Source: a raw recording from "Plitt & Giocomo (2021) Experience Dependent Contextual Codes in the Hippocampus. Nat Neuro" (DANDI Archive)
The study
Head-fixed mice ran virtual linear tracks whose appearance could be blended between two extremes (morph 0 and 1), during two-photon imaging of hippocampal CA1 through an implanted cannula. It asks how prior experience shapes how CA1 represents position and context.

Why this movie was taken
It is one of many sessions, not chosen for its content. Awake male mouse R3 (CaMKII-cre hemizygous) is from the Rare morph group, trained largely on the extremes. GCaMP6f in excitatory neurons of the pyramidal layer brightens as calcium rises with firing. Left: fluorescence. Right: same field, rise above each pixel's clip median divided by local noise; active cells are bright spots, fine speckle is noise. Clip 0-44.95 s, 140 frames, each averaging 5 raw frames (15.46 frames/s), then aligned and smoothed over neighbouring frames, so fast events are blurred. Pixels binned 2x2; no bleaching correction; scale not recorded; may be rotated or mirrored. Laps (nominal morph): 27 (0.75) to 1.2 s; 28 (0.5) 2.8-14.7 s; 29 (0.5) 16.4-26.5 s; 30 (0) 28.1-42.8 s; 31 (0.25) from 44.4 s. Rewards: 9.4, 21.8, 34.4 s. Licking: 7.2-11.0, 20.1-23.6, 32.5-40.5 s. Running slowed around rewards.

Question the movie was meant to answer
Which cells are active, when, and does activity relate to track position, morph, running or reward?

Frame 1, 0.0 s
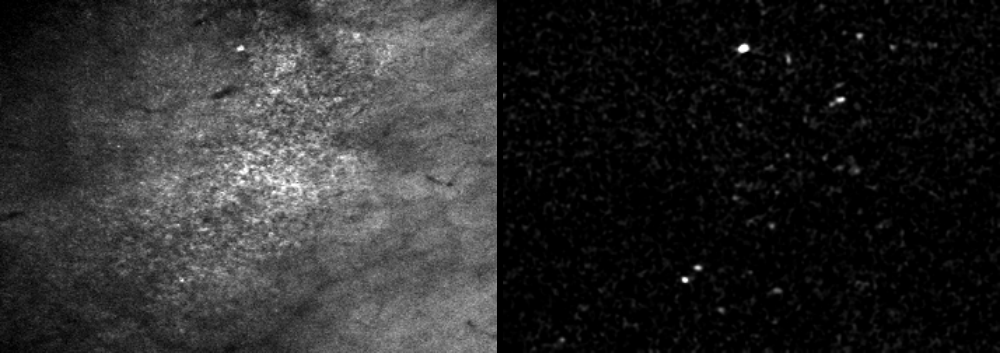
The field cuts through dorsal CA1, where pyramidal cell bodies pack into a thin curved sheet. The imaging plane probably meets that sheet in the central grainy band, where GCaMP6f-bearing somata crowd together, and passes into dendrite- and axon-rich neuropil in the smoother flanks, while blood vessels cast the dark streaks. CA1 pyramidal cells combine input from CA3 and entorhinal cortex. In other work, many fire only within a place field, in bursts that let calcium in through voltage-gated channels, and different contexts can recruit different sets of cells. The experiment asks how blending two familiar tracks changes that code in a mouse trained mostly on the extremes.

The mouse is finishing lap 27 (morph 0.75), and the population is in a sparse state: one cell at the upper edge of the band is strongly active and stands out even in raw fluorescence. A close pair lower in the band and an elongated spot, perhaps two neighbouring cells or a soma with a process, are also raised, while nearly all other cells sit near baseline. These cells could be end-of-track place cells, but because GCaMP6f decays over hundreds of milliseconds, their spikes may predate the clip. One frame cannot separate position from morph or running.

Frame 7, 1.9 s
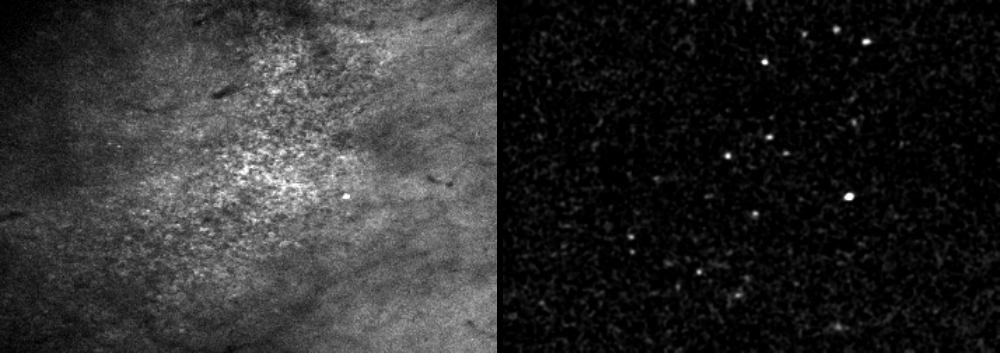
The active set has turned over almost completely as the mouse finished lap 27 and entered the gap between laps. The cell that dominated at the start faded to near baseline within about a second, probably because its burst had ended and calcium was being cleared from the cytosol, and the close pair lower in the band faded sooner. Other pyramidal cells took over in staggered fashion: one mid-band cell peaked around 1.0 s, a few more rose as the lap ended, and from 1.6 s a cell at the band's edge became the strongest, bright even in raw fluorescence.

The elongated spot is better read as two neighbouring cells, since one half faded while the other brightened.

Successive cells are scattered rather than adjacent, which fits the lack of strict place-field topography known in CA1. This could be a place sequence running into the track's end, or cells responding to the lap transition; later lap ends will test whether the same cells return.

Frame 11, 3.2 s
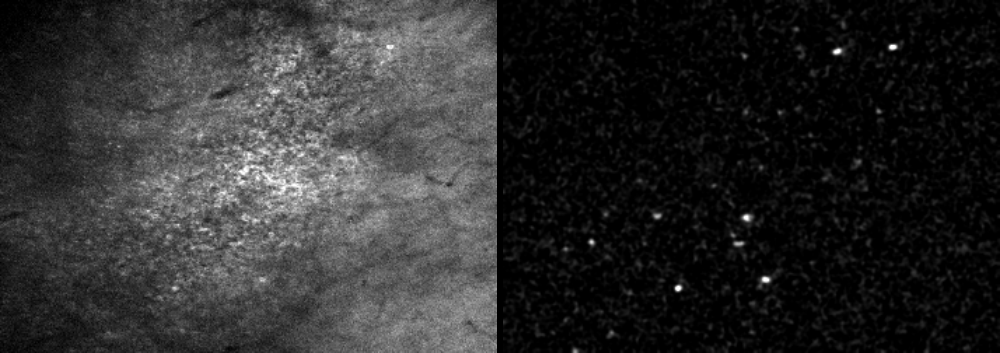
CA1 hands over from cells active in the gap between laps to a new set as lap 28 (morph 0.5) begins at 2.8 s. The band-edge cell stays strong to 2.3 s, then falls to near baseline by 2.9 s, as expected if its burst ended and calcium was being pumped out. Meanwhile a cell near the lower end of the band rises from almost nothing, is strongest at 2.6-2.9 s and is already dimming at 3.2 s. Because it rose before the lap started, the new track cannot have triggered it.

By 3.2 s, two cells at the upper end, one mid-band and one lower down are bright, having been faint or near baseline at 2.6 s. They are candidate start-of-track place cells, though the onset of the visual scene or a change in running could also drive them. If position drives them, they should return when lap 29, also morph 0.5, begins; starts at morph 0 and 0.25 will test for context dependence.

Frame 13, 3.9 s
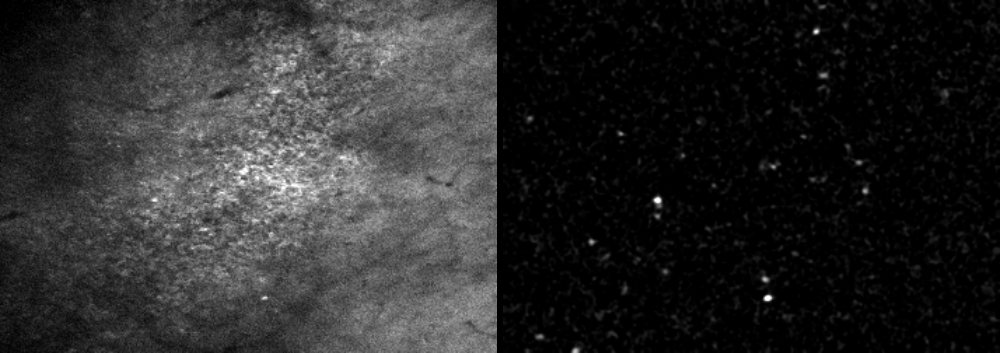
CA1 keeps replacing its active cells as the mouse runs into lap 28, with each cell active for roughly a second or less. The two upper cells and the mid-band cell that marked the lap's start weaken by 3.6 s and are near baseline by 3.9 s, while a cell farther toward the band's top end appears. The cell that rose before the lap began is also back near baseline. This brief, staggered firing is what short place fields crossed in sequence would produce, though time since lap onset or running speed could give the same order.

Two handovers involve close neighbours. Near the band's lower edge, one cell holds to 3.6 s and then fades as the cell beside it becomes brightest; on the opposite flank, a second pair does likewise. The partners overlap at fixed positions and the pairs switch in opposite directions, so tissue motion is an unlikely cause. Shared input is possible, but two pairs could be chance. Lap 29 will test whether the order repeats.

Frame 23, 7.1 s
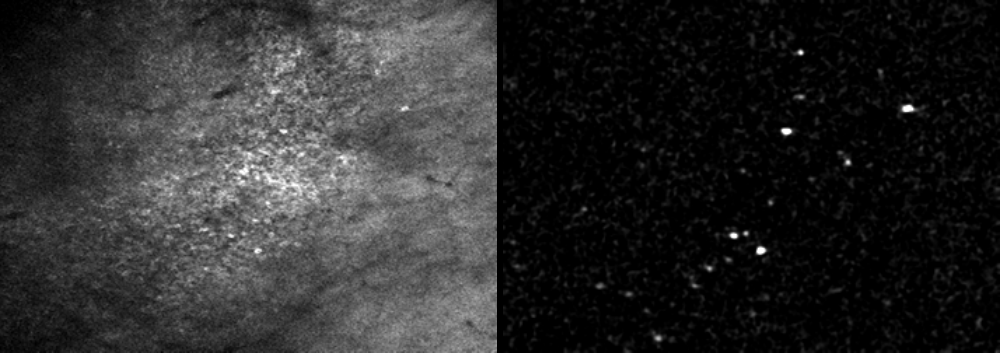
CA1 moves through two further sets of cells along lap 28, with a slight lull between them. Two upper-band cells that were faint or near baseline at 3.9 s are strong at 4.5-4.9 s and gone by 5.5 s, when few somata stand out. By 6.1 s a new set is active, including a touching pair whose members overlap without firing in step: one has been rising since about 4.2 s, its partner switches on only at 5.8 s, both peak near 6.1 s, and the later one is the last to fade, still weakly raised at 7.1 s. The cell just below them lasts from 6.1 to 7.1 s, perhaps because its place field is longer or because the mouse is slowing.

At 7.1 s a cell in the smooth flank, faint at 6.5 s, and another low in the band are bright even in raw fluorescence. Both were already strong by 6.8 s, ahead of licking at 7.2 s, so the recorded licks did not trigger them; approach to reward, slowing or position could. Licking on laps 29 and 30 will test this.

The cell near the band's lower edge stays detectable to 5.5 s and brightens again by 6.5 s, so some cells remain active, or fire repeatedly, well beyond a second.

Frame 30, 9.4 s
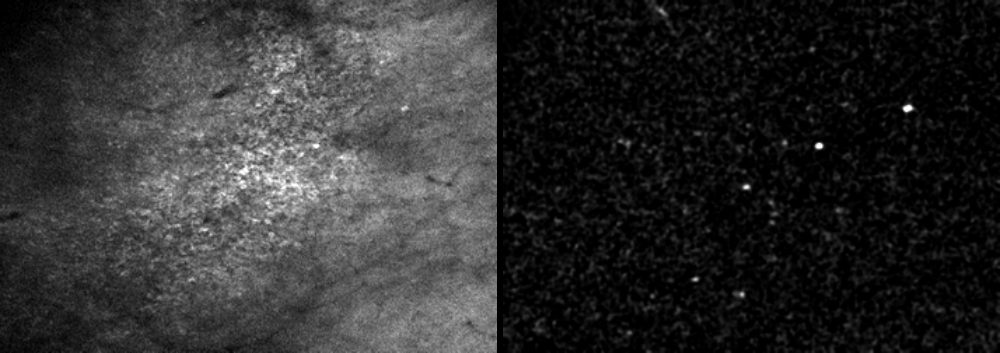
CA1 narrows from about a dozen active cells to a handful as the mouse licks ahead of the reward. Several lower-band cells are still handing over at 7.1-7.8 s. In one close pair, one cell fades as its neighbour brightens, and two cells below peak in turn at about 7.4 and 7.8 s. Most of this group is near baseline by 8.4 s, when other cells rise briefly in mid-band.

The smooth-flank cell behaves differently: it dims at 7.8 s, is strong again by 8.4 s and stays bright to 9.4 s. Slow GCaMP6f decay cannot explain that rebound, so it probably fired again. A band cell joins it by 8.7 s and strengthens, before reward, so delivery did not trigger it. Reward approach, licking, or lingering in a place field while slowing could sustain both.

A mid-band cell brightens at 9.4 s, but temporal smoothing prevents linking it to reward onset.

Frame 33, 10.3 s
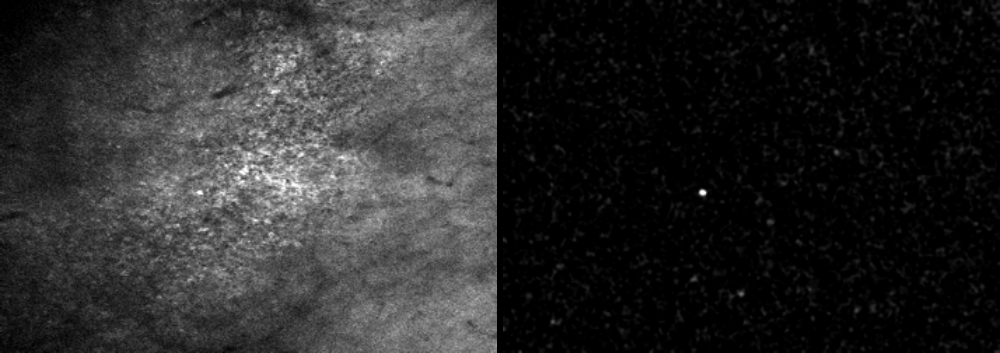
CA1 swaps its pre-reward cells for others just after delivery, ending with one dominant cell while the mouse is still licking. The smooth-flank cell and the band cell that joined it dim by 9.7 s, are faint by 10.0 s and gone at 10.3 s. This staged fade fits calcium clearance after their firing stopped near reward time. Because licking lasts to 11.0 s, licking alone does not explain their activity; reward anticipation or position remains possible. The mid-band cell seen at 9.4 s fades within a frame or two, so it shows no sustained reward response.

Two lower-band cells, already weakly active at 9.4 s, peak around 9.7-10.0 s and then decline; in the stronger one the fall exceeds a slight dimming of the whole field, so its firing has probably ended. A cell on the band's other side is faint at 9.7 s, clear at 10.0 s, about 0.6 s after delivery, and then strengthens, bright even in raw fluorescence. Consumption, slow movement or position past the reward site could drive it; the rewards at 21.8 and 34.4 s will test whether it returns.

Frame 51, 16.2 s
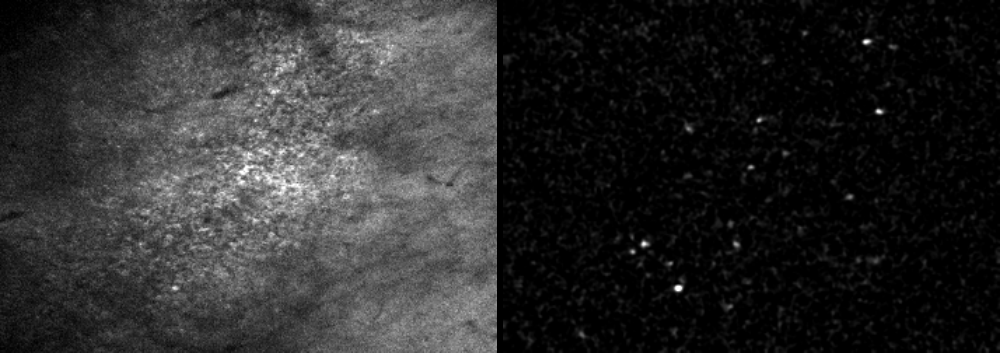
CA1 goes back from one dominant cell to sequential activity across many cells as licking stops and the mouse covers the last third of lap 28, speeding up from about 17 to 66 cm/s. The post-reward cell is gone by 11.3 s, two seconds after delivery, so it responds briefly if it responds to reward at all. By 12.3 s about a dozen scattered cells are active. A far-flank cell and one near the band's top are strong at 13.3 s, bright even in raw fluorescence, then fade as another set takes over by 14.2 s. The top cell is not the one that dominated at the end of lap 27, but the mid-band cell that peaked near 1.0 s does return at the same spot, from 13.9 to 15.2 s, so it is a better candidate for coding the end of the track.

The gap between laps also recalls its predecessor: about 20 of the nearly 30 cells active in the gap after lap 27 are active again here, against almost none in mid-lap. They include the band-edge cell, back from 15.2 to 16.2 s at roughly half its earlier brightness, and the lower-band cell that preceded lap 28, strongest at 16.2 s just before lap 29. Both laps were followed by this set despite different morphs, which favours a signal tied to the lap transition or the approaching start; two gaps cannot separate those from fast running.

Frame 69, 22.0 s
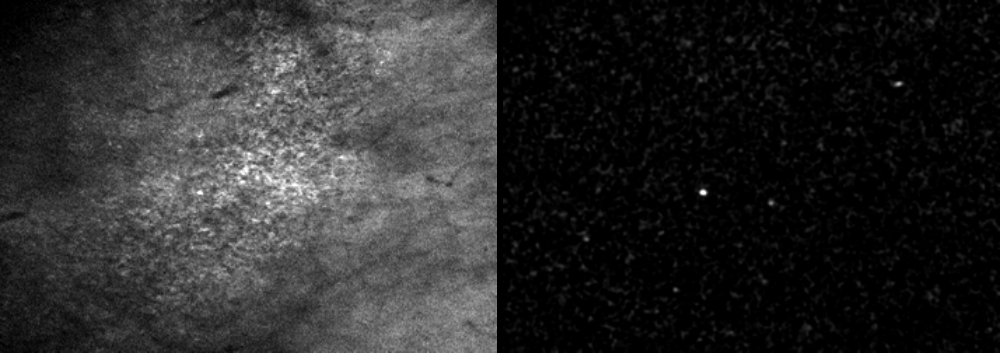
CA1 repeats much of lap 28's opening on a second morph 0.5 lap, and later a cell from lap 28's reward period returns. The pre-lap cell is gone by 17.1 s, as before, while nearly twenty others are active. Of 23 cells active in the first 1.6 s of lap 28, 14 fire again in the first 1.6 s of lap 29, against at most four in later windows. They include one of the two bright upper cells, though the other is only weakly active and different upper cells stand out beside it, and the neighbouring pair at the lower edge, which hands over in the same order. This supports a position or start-of-track code with some lap-to-lap variability.

An upper-band cell and a far-flank cell dominate at 18.1 s, and both are faint by 19.1 s. The population then thins to a few cells by 21.0 s as the mouse slows to about 15 cm/s. Lap 28's smooth-flank cell stays silent before this reward, so it does not simply signal anticipation or licking; the lower-flank cell active at 20.0-21.0 s is a different one. The band cell that joined it on lap 28 does fire again, from 19.4 to 20.7 s.

At 22.0 s, just after the 21.8 s reward, the cell that followed reward on lap 28 dominates again. The mouse is at about 279 cm, where this cell was silent on lap 28, so a fixed place field explains it poorly; reward, consumption or slowing are better candidates.

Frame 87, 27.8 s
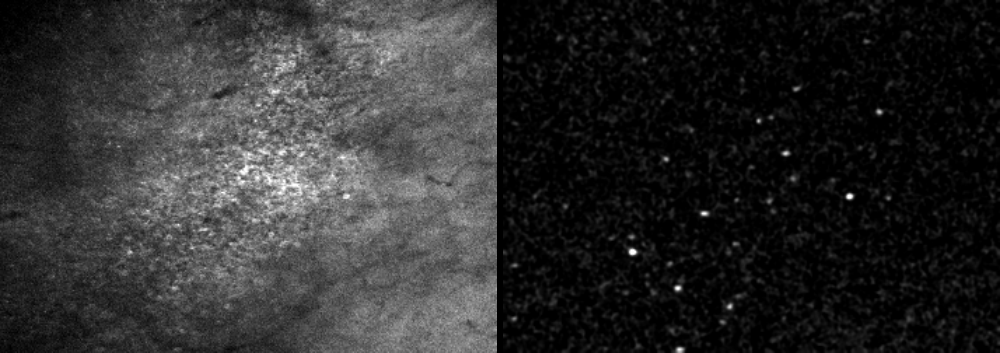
CA1 stays sparse while the mouse drinks, then recruits many cells as licking stops and running recovers, just as on lap 28. The post-reward cell stays strong at 22.0 and 23.0 s but is gone by 23.9 s, soon after licking ends at 23.6 s. It outlasts its lap 28 response, yet both began within about 0.6 s of delivery and ended near the end of licking, which fits consumption or the slow running that goes with it.

At 23.9 s a lower-band cell, bright even in raw fluorescence, and a mid-band cluster replace it. These are partly the cells that followed licking on lap 28: 9 of the 27 active then return, although reward came about 30 cm earlier on this lap, so their firing may follow reward or the return to running as well as position. Another lower cell takes over by 24.9 s. Late in the lap the mid-band cell from the ends of laps 27 and 28 fires for a third time, from 25.5 to 27.2 s, which favours a late-track place code. The top cell bright at 25.9 s is instead one that opened laps 28 and 29, so it probably has more than one field.

After lap 29 the band-edge cell is bright at 26.8 s and still at 27.8 s. It has now fired in all three gaps, with variable strength. The lower-band cell that preceded laps 28 and 29 is again active just before a lap begins, now beside a second lower-band cell.

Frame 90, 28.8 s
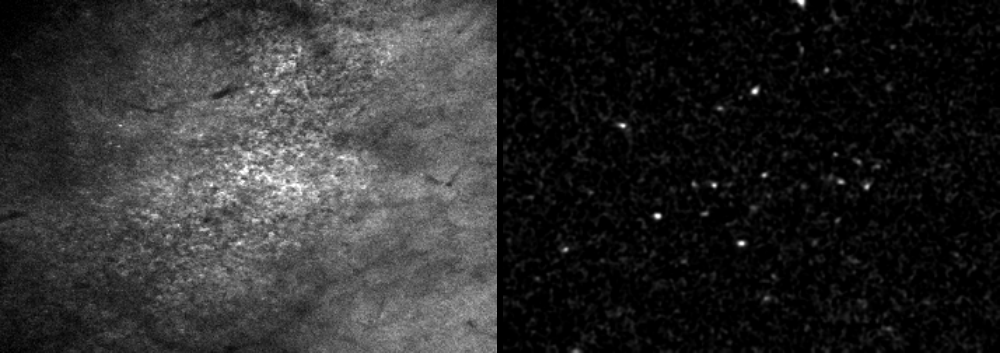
CA1 swaps its between-lap cells for a new set as lap 30 (morph 0) begins at 28.1 s. The band-edge cell weakens first, nearly gone by 28.5 s. Two lower-band cells stay strong at 28.1 s, then collapse by 28.5 s and reach baseline by 28.8 s. One of them is the cell that preceded laps 28 and 29, which has now faded soon after three lap starts; that fits an inter-lap or approach signal that ends as the track begins.

A mid-band cell bridges the change, rising before onset and still strong at 28.5 s. By 28.8 s about a dozen scattered cells are raised. In one lower-band spot the signal elongates at 28.5 s and then settles to one side, probably another handover between touching neighbours.

The upper cell that is strong at 28.8 s did not open the morph 0.5 laps. The one that opened both of them strongly is only faintly raised here, at about a quarter of its earlier rise, while an upper cell from the start of lap 29 fires at roughly half strength, peaking at 28.5 s. So part of the start-of-track set persists at morph 0 and part is weakened. That could reflect context, running speed or trial-to-trial variability; one lap cannot decide.

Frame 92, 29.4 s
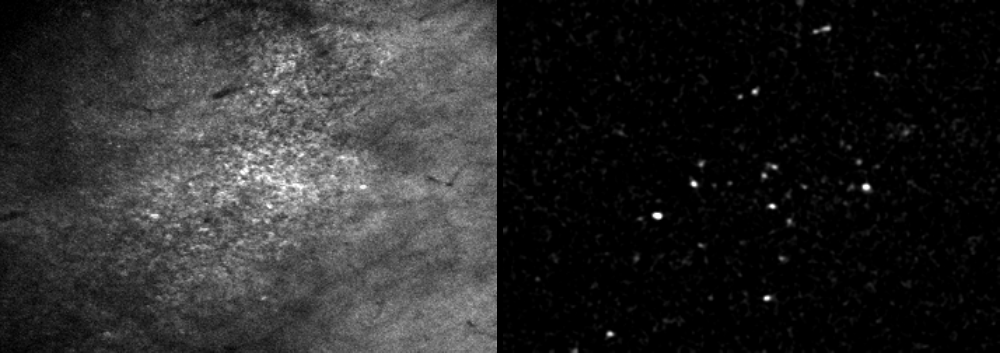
CA1 moves through a staggered sequence in the first 1.3 s of lap 30 (morph 0), with cells entering and leaving at different times. The lower-band cell that was strong at 28.8 s weakens by 29.1 s and is nearly gone at 29.4 s, and a far-flank cell fades with it. Meanwhile one cell low on the band's flank and another at its opposite edge strengthen and stay bright even in raw fluorescence, probably because they are still firing. A cell near the band's lower end rises by 29.1 s, and two more join only at 29.4 s. Because cells rise and fall together in time, a global brightness change cannot explain this turnover; short, overlapping place fields could, as could time since lap onset.

In mid-band, one cell strengthens as its close neighbour fades. The upper cell peaks at 29.1 s and then dims while a weak neighbour emerges; neither is one of the bright upper cells that opened lap 28. Even so, 12 of the 23 cells active in the first 1.6 s of lap 28 have fired again by 29.4 s, including the flank cell and the one near the lower end. The start of the morph 0 lap therefore recruits about half of that morph 0.5 set, as expected if position or lap onset is coded alongside any context difference.

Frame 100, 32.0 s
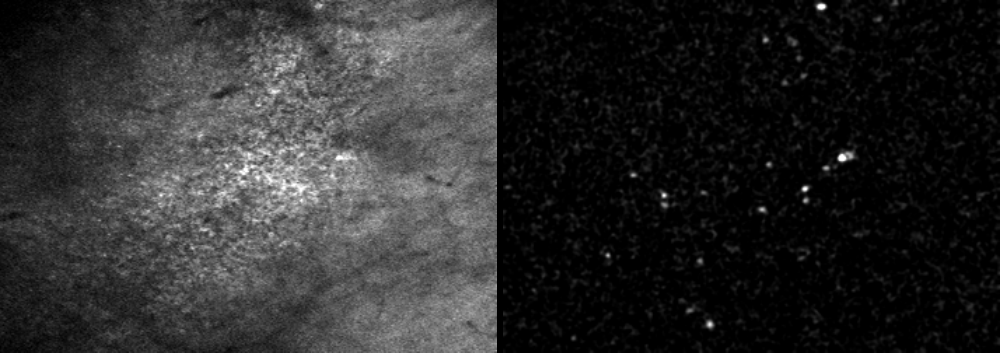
CA1 hands its activity through two further groups as the mouse runs from 1.3 to 3.9 s into lap 30 (morph 0). Most of the cells active at 29.4 s fade by 30.4 s. A lower mid-band cell, only just rising at 29.8 s, then dominates to 30.7 s, weakens at 31.0 s and is gone by 31.7 s. Another cell low in the band persists from 30.4 to 31.7 s, so response durations differ, as overlapping place fields of unequal length would predict.

By 32.0 s a cell on the band's flank is strongest, having been faint at 31.0 s, with a touching neighbour also raised; a cell at the band's top end joins it. Both brighten before licking resumes at 32.5 s, so the recorded licks did not trigger them. Position, slowing or reward approach could.

Two close mid-band cells alternate: the first fades, its neighbour is active at 31.7 s, then the first brightens again as the neighbour dims. That return suggests renewed firing, not a simple one-way handover.

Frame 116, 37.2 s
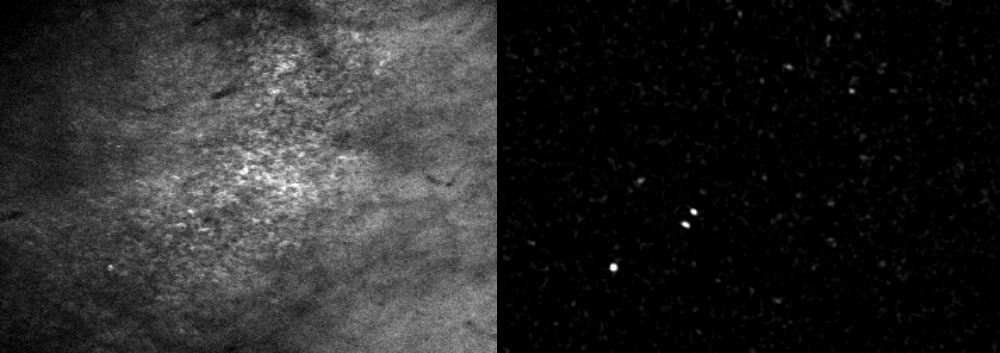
CA1 thins to a few rapidly changing cells as the mouse licks through reward at 34.4 s. The band-flank cell from 32.0 s is faint by 33.0 s, when another farther along that flank takes over. This second cell stays strong at 33.6 s and is gone by 34.6 s as a neighbour farther out brightens. It is not the smooth-flank cell of lap 28, which stays silent here as it did on lap 29, so that cell's firing before reward was confined to one lap.

After delivery the cell that followed reward on laps 28 and 29 fires for a third time, strong from 34.9 to 36.9 s and gone by 37.2 s, although licking continues. The mouse is near 289-304 cm, below the stretch where this cell fired on lap 28, so it seems to follow reward or consumption more than a fixed place, though slowing accompanies both. A weak rise at 32.0-32.7 s, before reward, shows it is not exclusive to delivery.

Other firing recurs. A mid-band cell is bright at 34.6 s, faint at 35.6 s and bright at 36.2 s, and a top-end cell also drops out and returns, while a spot touching the earlier band-flank pair is bright around 35.3-35.6 s. Slow indicator decay cannot explain such rebounds. Repeated bursts while the mouse lingers in a place field could; so could replay, which is known during drinking but too brief to identify here. By 37.2 s three lower-band cells dominate, bright in raw fluorescence.

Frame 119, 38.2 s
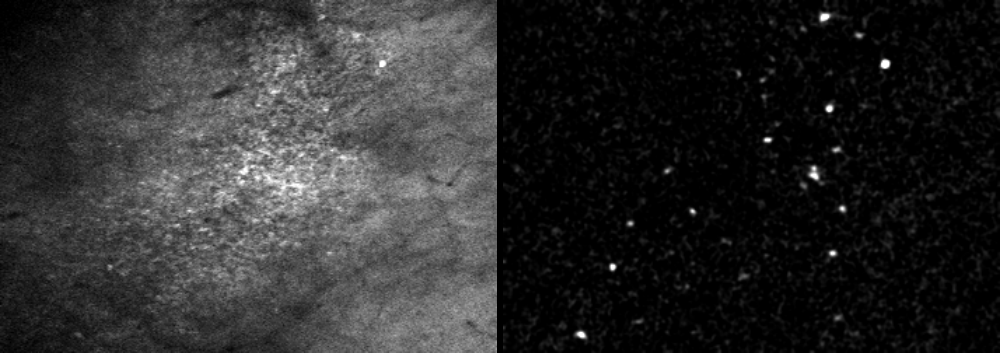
CA1 shifts from three active lower-band cells to more than a dozen scattered along the whole band, while the mouse is still licking. The close lower-band pair drops out in turn, one cell nearly gone by 37.8 s and its partner dim by 38.2 s. The third declines more slowly. A cell on the upper flank rises abruptly at 37.5 s and stays bright in raw fluorescence, so it is probably still firing. Others join at 37.8 s and several strengthen by 38.2 s, including a mid-band cluster that resolves into at least two touching cells.

This recruitment starts over two seconds before licking ends, so the earlier link to licking stopping on laps 28 and 29 needs loosening: the end of licking is not required. Renewed running into new place fields is a likely cause. A synchronous ripple-related event is also possible, though smoothing hides its timing, and brighter speckle suggests that the weakest cells are exaggerated.

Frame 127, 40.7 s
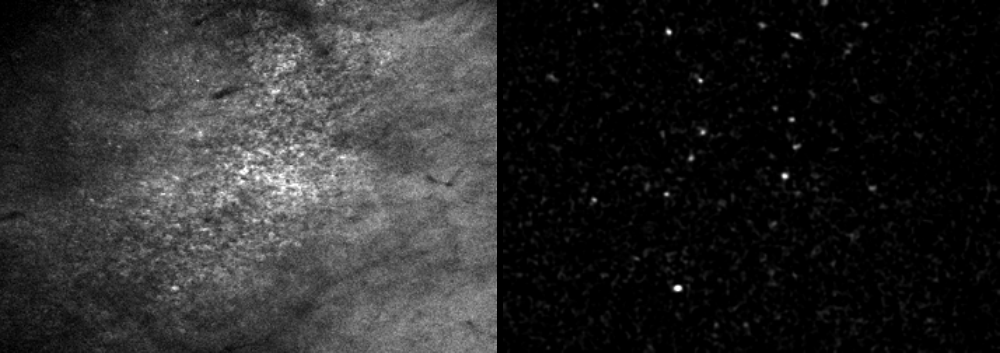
CA1 lets the set recruited around 38 s subside over nearly two seconds, then starts another as licking stops at 40.5 s. Some of the scattered cells drop out early: the lowest is nearly gone by 38.5 s and another fades by 39.1 s. Others outlast them, and the upper-flank cell, active since 37.5 s, holds to 39.8 s and is gone by 40.4 s. In the touching mid-band pair, one cell dims first while the other holds slightly longer.

The mouse advances only about 3 cm along the track from 38 to 40 s, so the long responses fit an animal lingering inside the same place fields. New cells join meanwhile: a flank cell rises from 38.5 s and is strong by 39.1 s, as is a top-edge cell that fades by 39.8 s. Their entry with so little progress needs something other than position, such as time since reward or repeated bursts, and such staggered entries and long responses argue against one ripple-related event driving the whole set.

After the lull at 40.4 s, a lower-band cell and a mid-band cell strengthen by 40.7 s. Both were already faintly raised before licking ended, so its end probably did not trigger them; resumed running or a new position could. The lower-band cell is the one that fired before laps 28, 29 and 30, now active in mid-lap, so the approach to a lap start is not its only trigger.

